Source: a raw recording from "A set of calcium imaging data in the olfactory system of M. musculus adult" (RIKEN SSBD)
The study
In vivo two-photon GCaMP imaging at several levels of the adult mouse olfactory system (sensory neuron cell bodies, their axon terminals in glomeruli, mitral/tufted cells), comparing activity during nasal airflow and during odors at several dilutions.

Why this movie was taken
It is one recording of many, not chosen for what it shows, and may be uneventful. A tracheotomized mouse receives octylamine 1:100 (inferred from the file label) for 12 s, with artificial sniffing at one cycle per 0.6 s (inferred). GCaMP3 is in mitral/tufted cells, probably dendrites in glomeruli (inferred). Onset at about 55 s is inferred, not recorded, so offset would be near 67 s. Both panels show the same 429 x 24 µm strip, 0.66 µm per displayed pixel. Top: gray fluorescence, lightly smoothed. Bottom: dF/F against the mean of 48-53 s, 4 µm blur: black no change, red +30%, yellow +80%, white +150% or more, blue -25%, cyan -50%. There are 264 frames, 0.106 s apart, each the mean of 3 scans, covering 48.0-75.8 s of an 81 s recording. Motion and bleaching are not corrected; detector offset is not subtracted. The narrow strip cuts structures off.

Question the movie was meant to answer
Does mitral/tufted cell fluorescence change around the odor period, where along the strip, and with what timing relative to odor and sniff cycles?

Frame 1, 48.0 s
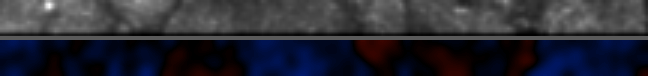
The strip probably crosses several glomeruli of the olfactory bulb, where mitral and tufted cells spread their apical dendritic tufts. GCaMP3 in these cells brightens when calcium enters during depolarization and spiking. Each glomerulus collects axons from sensory neurons expressing one odorant receptor type. Those axons excite the tufts with glutamate, while periglomerular and short-axon cells inhibit them, so an odor can raise calcium in some glomeruli and lower it in others. Airflow alone can drive the circuit, because many sensory neurons respond to mechanical stimulation as well as odor. With the trachea bypassed, the pump sets the sniff rhythm, and octylamine, an amine, will test which glomeruli add an odor response to that drive.

Odor is not expected for about 7 s, so this is the airflow-only state. Resting fluorescence fills broad, textured territories split by darker gaps, consistent with neuropil separated by glomerular borders, cells or vessels. Calcium is already uneven: a few patches sit modestly above their 48-53 s mean, while broad neighboring stretches sit slightly below it. Patches tens of micrometers wide suggest that tufts within a glomerulus fluctuate together, perhaps at different sniff phases, but one frame cannot separate that from noise or tissue movement.

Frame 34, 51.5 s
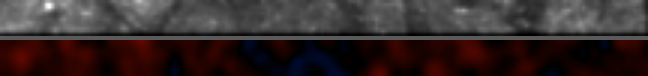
The mitral and tufted cells are in the airflow-only state, and their calcium already follows the sniff: it rises and falls every 0.60 s, long before the expected odor. The far left swings by about 10% either side of its mean and peaks near 48.4, 49.0, 49.6, 50.2, 50.9 and 51.4 s. The central stretch and the rightmost glomerulus keep the same period with swings of about 5%, while the tufts left of the dark gap on the right barely move.

The territories do not peak together. The central stretch leads the far left by about 0.1 s and the rightmost glomerulus falls between them, so each seems to have its own sniff phase. Sensory neurons that respond to air pressure are a plausible source, since mechanosensory input is thought to drive respiration-locked activity in the bulb (PMC8007577); differences in input timing and local inhibition could set the phases. A uniform brightness change would move every territory at once, and the borders hold still sideways, though depth movement cannot be excluded. The patches seen at 48.0 s were therefore one moment of this cycle, and the cycle sets the fluctuation an odor response must exceed.

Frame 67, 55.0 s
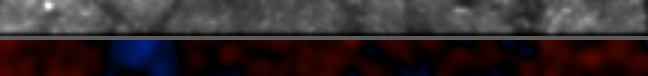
Airflow keeps pacing the mitral and tufted tufts at one pulse per 0.6 s, but one glomerulus answers only some of the inhalations. This wedge-shaped territory, about 45 µm wide in the strip and framed by dark borders, rises about 15% near 52.1 s, stays below baseline through the next inhalation at 52.7 s, rises again by 10% at 53.3 s, gives weaker pulses at 53.8 and 54.3 s, and then stays low at 55.0 s. The far left pulses on all of these cycles, with a swing just as large (about 10% either way), so the wedge stands out by skipping, not by swinging harder.

Because the low signal at 55.0 s stops at the wedge's borders while its neighbors rise, a failure of drive or stronger inhibition within that glomerulus explains it better than movement of the tissue as a whole. Its airflow-driven sensory input may be near threshold, so that small differences between inhalations decide whether its tufts respond. A similar miss came at 52.7 s, so the one at inferred odor onset is not evidence of odor inhibition. No odor response is visible yet.

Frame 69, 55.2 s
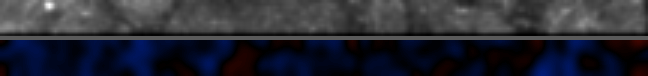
Mitral and tufted tufts along most of the strip are in the falling part of the sniff cycle, so their calcium sinks together for a moment. The far left, the central stretch and the rightmost glomerulus peak near 54.9-55.0 s, about 5% above baseline, and are about 3-4% below it by 55.2 s. The wedge, which did not join the inhalation at 55.0 s, simply stays about 5% low, so for now it no longer stands apart from its neighbors.

Falls of this size and speed have ended every airflow pulse since 48 s, so a pause between inhalations, with calcium clearing from the tufts, is enough to explain this one. Odor-evoked inhibition is not needed, and nothing about the lull separates it from earlier ones. No glomerulus shows a clear odor response yet.

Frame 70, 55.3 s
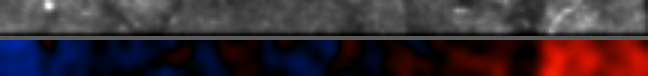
Mitral and tufted tufts in the rightmost glomerulus have fired together, giving the first plausible odor response. Their territory, at least 70 µm wide and cut off by the strip's end, goes from slightly below baseline to roughly 20-25% above it in one 0.1 s step. The jump fills the territory and stops at the dark gap on its left, while the far left of the strip is still sinking below baseline, so a general brightness change cannot explain it. Tissue motion would have to respect that same border.

Octylamine probably activates the sensory neurons feeding this glomerulus, and their glutamate, perhaps amplified by excitation among the tufts, drives a synchronous burst that lets calcium in. The timing fits the inferred onset and the start of an inhalation, and the rise already exceeds this glomerulus's airflow pulses, which stayed under 10%. The territory across the gap rises only weakly, perhaps from weaker input. Whether the signal lasts or repeats with the next sniffs will test this against a chance airflow-driven burst.

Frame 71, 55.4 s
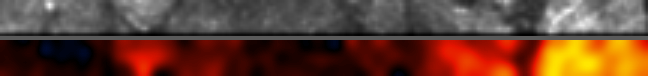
Octylamine's probable activation is growing and now involves several glomeruli. Mitral and tufted tufts in the rightmost glomerulus keep loading calcium, from about 20-25% to roughly 55-80% above baseline, so the first jump was not a one-frame flicker. The territory across the dark gap, only weakly raised before, reaches about 30%, and the wedge-shaped glomerulus far to the left climbs from near baseline to about 20-30%. The stretches between them rise by no more than about 10%.

Because the wedge lights up while its neighbors change less, the activity is not simply spreading along the tissue; each glomerulus probably receives its own sensory input. The strongest responder is also the first, but in other work on the dorsal bulb a glomerulus's latency was not set by its response amplitude alone (PMC6768483), so the order probably also reflects where and when each receptor meets the odor. A weaker rise also becomes detectable later. The wedge already pulsed with airflow, so a part of its rise, which its earlier pulses of 10-15% bound, may be the next inhalation.

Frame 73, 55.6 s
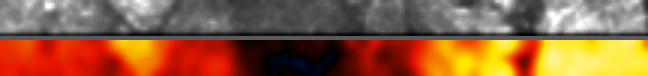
Octylamine's probable response has recruited most of the strip, one glomerulus after another within a single sniff cycle. Mitral and tufted tufts at the far left, below baseline until 55.4 s, jump to about 20% at 55.5 s and 30-35% at 55.6 s, about 0.2 s after the rightmost glomerulus; they were late, not unresponsive. The wedge reaches about 60-70% and the territory beside the rightmost gap about 60-90%. The rightmost glomerulus passes 100%, but its rise is slowing, probably as the initial burst eases or inhibition builds.

A central stretch stays at or slightly below baseline, with a sharp edge against its rising left neighbor. Its sensory axons may carry receptors that respond poorly to octylamine, or periglomerular and short-axon cells may hold its tufts down; the dip is too small to establish inhibition. This silence argues against a general brightness change, and weak rises beside bright glomeruli may include scattered light.

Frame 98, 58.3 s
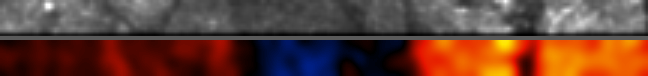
Octylamine's probable response arrives sniff by sniff, and its pulses are sustained in some glomeruli and fading in others. Mitral and tufted tufts in the rightmost glomerulus peak at about 125% at 56.0 s, then at 112, 103 and 90% on the next inhalations, and the trough at 58.3 s reaches about 50%. Those across the gap keep reaching about 70-80%. The wedge pulses to about 40-50% until 57.4 s and only 25% by 57.9 s. The far left returns to about 25-30% with every inhalation through 57.9 s, falling to 3-10% between them.

The 0.6 s period is the one already present during airflow, so odor rides on the same pump-paced drive. Receptor adaptation and inhibition of sensory terminals could weaken the rightmost glomerulus and the wedge.

The central stretch has sunk to about 5% below baseline on average, with troughs near 10%, and its airflow pulses have shrunk to about half their earlier size. Losing both level and rhythm points to reduced airflow drive or local inhibition. In other work, suppression of these cells nearly always came with less glutamate input (PMC8059884), which favors weaker drive. Movement in depth could contribute.

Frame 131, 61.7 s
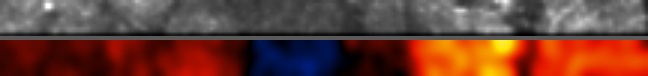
Octylamine's probable response is still delivered in sniff-sized pulses, on a level that falls faster in one glomerulus than in its neighbor. Mitral and tufted tufts left of the dark gap swing between about 45-50% and 70-80% above baseline, their average easing from about 65 to 55%. Those in the rightmost glomerulus, at first the stronger responders, drop from peaks of 75-80% to just under 60%, with an average near 45% by 61.7 s. Because the two fade to different degrees, falling odor concentration alone is a poor explanation; their sensory inputs probably adapt, or are inhibited, unequally.

The far left and the wedge pulse on the same 0.6 s beat and usually peak together, for example at 59.2 s, but the wedge's pulse height varies from about 20 to 37%. Its input therefore changes between inhalations without losing the rhythm.

The patch just right of the wedge, active briefly at odor onset, now loads calcium slowly, from about 12% to 20-25% by 59.2 s, as a delayed or facilitating input would. Near 61 s its pulses stop following the far left. The central stretch stays about 5% low without deepening, which fits sustained loss of drive better than progressive bleaching.

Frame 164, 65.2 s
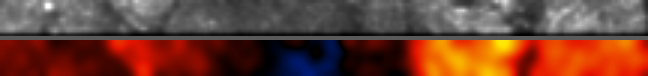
Octylamine's probable response has reached a steady average in the two rightmost glomeruli, while each inhalation still drives a large pulse. Mitral and tufted tufts left of the dark gap swing between about 35 and 60% above baseline, and those in the rightmost glomerulus between about 20 and 50%, with averages near 45-50% and 35-40% that hardly change. Sensory adaptation and inhibition of the terminals have probably come into balance with continuing odor input.

The wedge is less stable: its pulses shrink to about 10-13% around 63 s and recover to 25-27% by 64.6 s, falling back to 8-15% between them.

The patch just right of the wedge has changed its place in the cycle. It pulsed with the far left before odor and at onset, but since about 62 s it peaks, at 25-30%, when the others are in their troughs. Late-phase excitation, inhibition during the others' pulse, or a shift in which cells dominate could do this; mitral and tufted cells prefer different sniff phases in other recordings (PMC7378796). A fixed rhythmic movement would not readily reverse one patch's phase.

The central stretch stays about 5% low, with small pulses.

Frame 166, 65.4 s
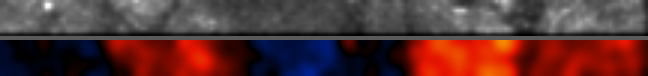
The odor-driven glomeruli are passing through an ordinary trough of the sniff cycle while one small group of tufts fires in the opposite phase. Within about 0.2 s, mitral and tufted tufts left of the dark gap fall from about 55 to 35% above baseline, the rightmost glomerulus falls from about 40 to 20%, and the far left drops from about 12% to baseline.

Odor offset is not expected until about 67 s, and falls of this depth have come every 0.6 s throughout the response, so this is probably the pause between inhalations, with GCaMP3 signal decaying.

Just right of the wedge, a patch 20-30 µm wide climbs from about 13% to 25-30%, while the wedge itself eases from about 23 to 15%. The patch keeps the late phase it has held for several seconds, so its tufts probably receive separate or later drive, though a bright process shifting into focus could contribute.

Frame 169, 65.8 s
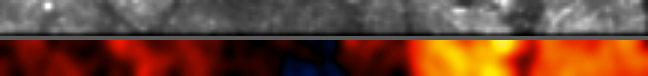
Mitral and tufted tufts have rebounded from the trough, probably because the next inhalation delivered another pulse of octylamine. The rightmost glomerulus leads, climbing from about 20% to 30% above baseline by 65.5 s and 45-50% by 65.8 s. The tufts left of the dark gap make their main jump by 65.7 s and reach about 65%, and the far left rises from below baseline only at 65.7-65.8 s, to about 10%.

This is the order seen at odor onset, and it has held on average over the sniffs since then, with the rightmost glomerulus running about 0.05 s ahead of the other two. A characteristic delay for each glomerulus, set by its own sensory input and circuit, fits best.

The small patch right of the wedge runs opposite, fading to about 15% as the others rise, so a uniform brightness change cannot explain everything. The central stretch comes back toward baseline, leaving only a small low area, but this is the crest of its own small sniff pulse; its average remains about 5% low, so its loss of drive or inhibition persists. Movement in depth or scattered light could contribute.

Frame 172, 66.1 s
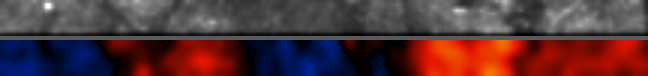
The shared input pulse is fading again, and the rightmost glomerulus, which led the rebound, also leads the fall. Its mitral and tufted tufts drop from 45-50% to about 35-40% above baseline by 65.9 s and about 20% by 66.1 s, while those left of the dark gap hold near 60% until 65.9 s and then fall to about 37%. The far left sinks to nearly 10% below baseline, and the central low area widens again.

This trough comes 0.6 s after the one at 65.4 s and before the expected offset, so a pause between inhalations with GCaMP3 decay is the likely cause.

The small patch right of the wedge again runs opposite, mostly jumping at 66.1 s to about 25%. Its tufts may receive late-phase drive. Rhythmic movement in depth that brings its bright processes into focus while dimming others could look alike, but the same patch pulsed with its neighbors during airflow, so movement alone would have to reverse its effect.

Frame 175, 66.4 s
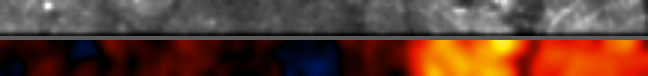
Mitral and tufted tufts are taking up calcium again, probably as another inhalation delivers octylamine, and the glomeruli join in the same order as before. The rightmost glomerulus leads, jumping from about 20% to 30-35% above baseline by 66.2 s and leveling off near 40%. The tufts left of the dark gap make their main rise by 66.3 s and reach about 60%, while the far left returns from below baseline to near or just above it at 66.3-66.4 s.

The leading jump comes 0.6 s after the one at 65.5 s, as expected for sniff-timed input with glomerulus-specific delays. A single shift in depth should affect all territories at once, so it fits this staggered order poorly.

The small patch right of the wedge again fades, to about 10%, consistent with opposite-phase drive. The wedge stays only weakly raised, and the central low area shrinks but persists.

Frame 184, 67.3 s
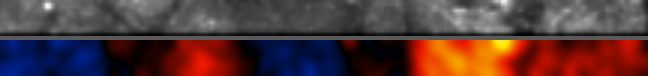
Mitral and tufted tufts complete another cycle of falling and rising calcium, probably still paced by inhaled octylamine. The tufts left of the dark gap dip to about 42-46% above baseline at 66.6-66.7 s, reach about 67% at 66.9-67.0 s and dip again by 67.2 s. The rightmost glomerulus goes from about 20% to 40-45% and back. The beat is still 0.6 s.

Both right-hand glomeruli rise by 66.8 s, and the rightmost one peaks at 66.9 s, while the far left is still below baseline at 66.8 s and peaks only at 67.0 s. Its delay repeats.

The small patch right of the wedge again peaks in the troughs, at 66.7 and 67.3 s. Late-phase drive could explain this. Rhythmic tissue movement is less likely, because the patch shared its neighbors' phase during airflow.

The latest trough is no deeper than the previous ones, so odor offset, inferred near 67 s, has no visible effect yet.

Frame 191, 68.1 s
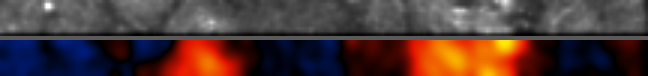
Octylamine's drive is probably ending, and the glomeruli are letting go of it differently. On the inhalation near 67.5 s, mitral and tufted tufts in the rightmost glomerulus reach only about 20% above baseline, half their previous pulse, then drop to near zero by 67.9-68.0 s and do not recover at 68.1 s. Those left of the gap still give a full pulse to about 70% at 67.6 s and rebound from about 40 to 50-55% at 68.1 s. The missing pulse, with a trough clearly deeper than its predecessors, fits the inferred offset near 67 s plus GCaMP3 decay. The left-of-gap glomerulus may still respond because its receptors detect residual odor.

The patch right of the wedge no longer falls when the others peak: from 67.4 s it stays near 27%, then climbs to about 40-45% by 68.0 s and spreads to about 35 µm. Release from odor-evoked inhibition could produce such an off response. Other cells around the glomeruli fire at odor offset, some as a rebound from inhibition (PMC3578271). The far left meanwhile sinks to about 15% below baseline at 67.9 s, possibly through inhibition or lost airflow drive. Movement in depth remains possible, and later cycles will show whether these changes last.

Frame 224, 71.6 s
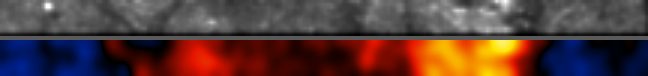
Mitral and tufted tufts have entered an after-odor state in which the glomeruli recover separately, and the most persistent one loses its sniff rhythm. Tufts left of the dark gap average about 50% above baseline until 70 s and edge up to nearly 60% by 71.6 s, but their pulses, about 12% either side of the mean during odor, shrink to about 2%. GCaMP3 decay is too fast to explain the level: the rightmost glomerulus went dark within half a second. Odor still arriving with each inhalation should pulse, so steady excitation among the tufts, or octylamine lingering in the mucus, fits better. The rightmost glomerulus stays about 5-10% below baseline, suggesting that its odor drive has ended, perhaps with lingering inhibition.

The patch right of the wedge peaks at about 45-50% at 68.5 s and fades to about 25-30%, as a decaying off response would, still pulsing opposite to the far left. The central stretch climbs to about 5% above baseline and its pulses regain their pre-odor size, fitting release from its earlier suppression. A narrow strand beside the left-of-gap glomerulus reaches about 20-25%. The far left stays about 8% low without sinking further, unlike bleaching.

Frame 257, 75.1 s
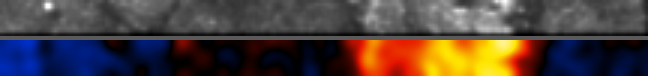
Mitral and tufted tufts are diverging further after the odor: one group winds down while another builds. The patch right of the wedge loses its after-odor calcium, from about 25-30% above baseline to roughly 18% by 72.7 s and near baseline by 75.1 s. This is slower than GCaMP3 usually decays, so its excitation probably tapers off, as expected of an off response. The wedge is near baseline, the far left stays low and the rightmost glomerulus slightly low.

The tufts left of the dark gap still hold about 60-75%. Their sniff pulses, nearly absent earlier, return weakly, now highest when the far left is lowest. Beside them, the narrow strand expands into a bordered territory about 30 µm wide, reaching 35-45% by 74 s. Its brightest part lies away from the glowing neighbor, so scattered light is a poor explanation. The same slow rise at the same delay appears in three other octylamine trials of this field, so chance focus drift is unlikely; delayed or recurrent excitation, or a slow odor-linked tissue shift, remain possible.

The central stretch still pulses about 5% either side of a level slightly above baseline; at 75.1 s it is only passing its trough, so its release from suppression persists.

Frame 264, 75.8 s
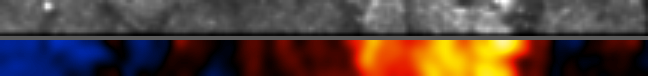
Mitral and tufted tufts still swing within a single sniff, so the slow after-odor state rides on the airflow rhythm that has run since before the odor. The far left climbs from about 15% below baseline at 75.1-75.2 s to near baseline by 75.4 s, then sinks again by 75.8 s. Tufts left of the dark gap do the reverse, easing from about 74 to 54% at 75.4-75.5 s and recovering to 74% by 75.7 s. The central stretch also rises weakly, falls and rises, leading the far left by about 0.1 s, the same lead it had during airflow before odor.

During odor the far left and left-of-gap tufts rose nearly together; now they oppose each other, while the far left and center have kept their relation. The change is therefore local to the left-of-gap glomerulus, where losing odor drive may have left inhibition or a later-phase input in control. Rhythmic movement in depth could also produce opposite changes.

The bordered territory beside them joins this swing, dipping from about 36 to 31% and rising to about 44%, its highest value yet, so its slow rise may not have finished. The rightmost glomerulus remains near baseline, with no renewed odor response.

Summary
In each olfactory bulb glomerulus, sensory axons sharing one receptor type excite mitral and tufted tufts, while local interneurons restrain them. GCaMP3 reports the resulting calcium. Before 55 s, airflow alone already drove pulses of 5-10% every 0.60 s, with the central stretch peaking about 0.1 s before the far left and a wedge-shaped glomerulus skipping some inhalations. At 55.3 s the rightmost glomerulus jumped 20-25% above baseline. Within about 0.3 s its neighbor across the dark gap, the wedge and the far left followed, while a central stretch stayed flat, then sank about 5% on average and lost about half of its airflow pulse. The rightmost glomerulus peaked near 56 s at about 125% and faded to an average of 35-40%, probably through adaptation and inhibition; its neighbor kept an average of 45-70%. Both pulsed with every inhalation. At 67.5-68.0 s the rightmost response collapsed. Its neighbor stayed raised to the end but nearly stopped pulsing for several seconds, a patch right of the wedge brightened to 45-50% and faded by 75.1 s, and a bordered territory beside the left-of-gap tufts rose late.

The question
Yes for whether, where and sniff period; only partly for odor timing. Fluorescence rises most in the two right-hand glomeruli, less in the wedge and far left, and falls weakly in the center (compare 48.0, 55.4 and 65.2 s). The first large rise, at 55.3 s, and the rightmost collapse, at 67.5-68.0 s, fit the inferred onset and offset, but neither time was recorded. A 0.60 s rhythm runs before, during and after odor, with region-specific lags: during odor the center leads the far left by about 0.08 s and the rightmost glomerulus leads it by about 0.06 s. The inhalation itself was not recorded, so absolute sniff phase is unknown. Three other octylamine trials of the same field repeat the map, the lags and the late changes, which makes noise and chance focus drift poor explanations. There is no odor-free control, and stimulus-linked tissue movement in depth is not excluded.

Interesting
1. Two neighboring glomeruli release the odor differently: the rightmost, first and strongest, is back at baseline by about 68 s, while the one across the gap averages 50-65% to the end. Its sniff pulses shrink from about 12% to 2% either side of the mean, then return weakly, opposite to the far left (75.8 s). Steady tuft excitation, or odor lingering in the mucus, fits this better than odor arriving with each inhalation. The difference is clear; the cause is not. Measure odor at the nose, vary concentration and image sensory terminals alongside tufts.

2. The patch right of the wedge pulses with the far left before odor and at onset, then from about 62 s peaks in the others' troughs (65.4, 66.1, 66.7 and 67.3 s), reaches 45-50% at 68.5 s and fades over several seconds. Late-phase drive followed by an off response after inhibition would fit. Confidence that the change is real is fairly high, since it repeats across trials; confidence in the mechanism is low. Record sniff phase, add a calcium-insensitive marker and block GABA receptors.

3. The narrow strand beside the left-of-gap tufts grows into a bordered territory at 35-45% by 74 s, with the same delay in the other trials. Delayed excitation between glomeruli or slow facilitation is possible; confidence is moderate that it follows the odor and low on the cause. Use volume imaging and odor-free controls.

